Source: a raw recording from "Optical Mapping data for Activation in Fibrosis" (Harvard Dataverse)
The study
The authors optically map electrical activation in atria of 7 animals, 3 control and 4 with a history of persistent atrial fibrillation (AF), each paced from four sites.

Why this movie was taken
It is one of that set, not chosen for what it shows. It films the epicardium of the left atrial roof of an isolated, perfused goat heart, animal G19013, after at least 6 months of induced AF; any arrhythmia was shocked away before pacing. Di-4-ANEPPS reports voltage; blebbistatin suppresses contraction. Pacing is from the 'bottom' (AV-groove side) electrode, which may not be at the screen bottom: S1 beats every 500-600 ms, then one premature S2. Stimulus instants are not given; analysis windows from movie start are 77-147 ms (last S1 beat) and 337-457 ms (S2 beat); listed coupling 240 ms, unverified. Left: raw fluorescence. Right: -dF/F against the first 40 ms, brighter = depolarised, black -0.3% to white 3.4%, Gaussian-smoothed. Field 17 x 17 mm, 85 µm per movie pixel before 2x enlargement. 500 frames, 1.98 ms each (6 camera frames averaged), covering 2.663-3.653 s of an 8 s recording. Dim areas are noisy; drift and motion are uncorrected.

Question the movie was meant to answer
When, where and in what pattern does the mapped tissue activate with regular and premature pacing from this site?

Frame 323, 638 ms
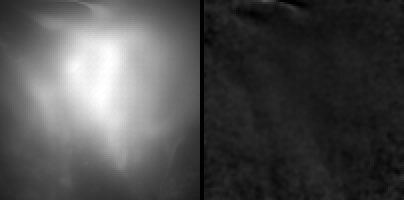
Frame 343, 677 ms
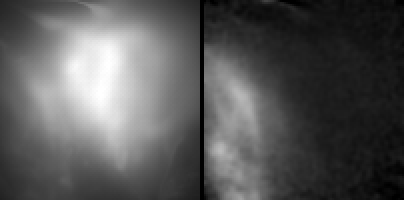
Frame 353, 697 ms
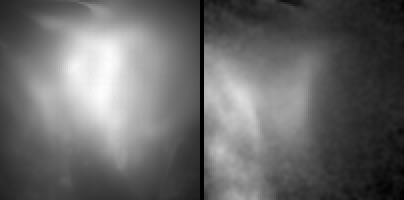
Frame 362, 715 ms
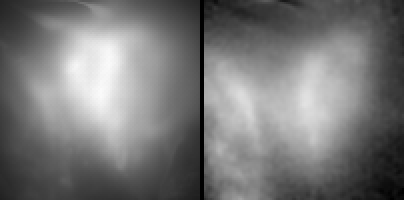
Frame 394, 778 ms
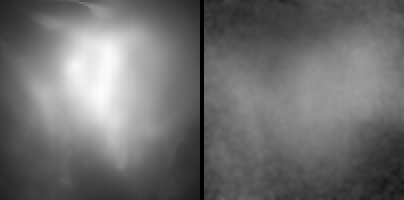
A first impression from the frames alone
A non-protocol beat after S2 enters from the lateral rim and crosses the roof in the reverse direction. Seen: the sheet is dark at 647 ms. The lateral muscle is lit alone at 677 ms, mid-field joins by 697-705 ms, and the opposite flank follows by about 733 ms. Both paced beats start mid-field and reach the lateral muscle late. The background describes only S1 and one S2. Inference: possible sources are an ectopic focus, one re-entrant cycle outside the field, an echo returning through another atrial route or the AV node, or an undocumented stimulus. One beat with no repeat by 988 ms cannot separate these. Extra beats after S2 in other hearts of this dataset argue against an AF-specific reading.

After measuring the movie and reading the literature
Extra unpaced beat follows the premature beat
About 300 ms after the premature beat activated this goat's left atrium, one extra electrical wave entered from the lower-left edge of the view and swept across; unlisted beats also followed the premature beat in two of five other hearts, one of them a control, and what caused them is untested.

What cannot be tested comes first: there is no stimulus trace, intrinsic rate, full recording or view beyond the field, so the cause of this beat is open.

The beat itself is seen. The authors' table lists two beats; the movie holds three. The third lit a spot on the bottom edge at the left rim at 647-653 ms, ran up the rim, reached the lateral tissue by about 671 ms, mid-field at 699 ms and the right edge at about 723 ms. Its amplitude and recovery are normal. The same detector gave only two isolated 33-35 px hits in quiet stretches, against a 2174-px spreading cluster here. Averaging six camera frames, smoothing and baseline normalisation can blur onset by a few milliseconds, and scattered light blends neighbours, but cannot create a travelling wave with recovery. Drift is slow and common to all corners. The 1 s excerpt does limit us: it hides later beats and any earlier rhythm.

S2 resembles S1 (timing correlation 0.91); the third beat does not (-0.42). 'Reverse direction' holds only for the left half, since paced waves spread both ways from mid-field. The right half is crossed left-to-right in all three beats, in 27, 39 and 21 ms; the left strip delays either direction similarly, so one-way block is not shown.

Unlisted beats follow S2 in 3 of 6 hearts: this one (one beat), G19003 with AF history (three, 196 ms apart) and control G19008 (two). Against a common mechanism, couplings are 303, 315 and 156 ms, entry sites differ, and three hearts show no clear extra beat. G19011's late step is glare, and G19004's late left half may be slow S2 conduction. No AF-versus-control claim is possible with 2 of 4 and 1 of 2.

My inference is a non-driven atrial response after S2 (about 65%), re-entrant or focal. The measurement most against it is that the beat comes 562 ms after the last regular beat, within the 500-600 ms pacing range chosen from intrinsic rate. A sinus beat not reset by S2 could fall there (about 22%). A pulse from another electrode is also possible (about 10%).

The nearest paper opened, PMC8496790, analyses S1 and S2 only, but states that S2 sometimes started AF and excludes one spontaneous beat. What remains new is one undescribed example of a familiar event.

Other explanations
1) Intrinsic sinus or escape beat, about 22%. For: S1-B3 562 ms lies within the 500-600 ms S1 range set from the intrinsic rate; not reset by S2, it would fall near here. Against: pacing normally outruns the intrinsic rhythm and S2 should reset it; G19012 stays silent about 660 ms after S2 onset, G19004 about 520-630 ms and G19011 about 650 ms apart from the artefact, but other hearts' rates do not fix this one's. Test needed: intrinsic cycle length and full recording; cannot be run.
2) Undocumented stimulus, about 10%. A continued S1 from the same electrode is unlikely (site differs from both paced beats). Another electrode is not excluded. Test needed: stimulus log; unavailable. Absence of an optical jump is no proof.
3) AV-nodal or ventricular echo, about 2%. No usable ventricular signal.
4) Artefact (motion, lamp, glare, averaging), under 1%.
5) Re-entry inside the field, under 1%: field quiet just before and first light at the edge. The left strip delays both directions similarly (26, 34 and 28 ms), so no one-way block is shown.

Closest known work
PMC8496790 (opened, passages): nearest paper opened; same preparation and protocol, reports S2-induced AF and one spontaneous beat from an unexpected side. Left as new: only the description of this single post-S2 beat and its entry edge. PMC4729779 (Angel 2015; opening failed): its title says fibrosis architecture and premature stimulation facilitate initiation of re-entrant activity; PMC8496790 says goats, appendage electrodes; likely closer, content unread. PMC1502043 (sinoatrial re-entry review; not opened): echoes after premature beats are classical, another site. PMC7074567 (not opened): spontaneous human atrial extrasystoles, not S2-related.

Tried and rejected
Stimulus artefact: no single-frame jump near 650 ms, inconclusive. Ventricular timing from motion: nothing usable. Small ripples at about 320 and 600 ms: same in all corners, common-mode. One-way block at the left strip: similar delay both ways. AF-specific effect: control G19008 has extra beats too. Fixed coupling or entry across hearts: not found. Detector false positives: small hits of 33-42 px occur in quiet stretches and artefacts reach thousands of px in G19011, so size alone is not proof; B3 rests on ordered spread plus normal recovery. First draft errors corrected: G19003 has three extra beats, not two; right-half transit times remeasured.

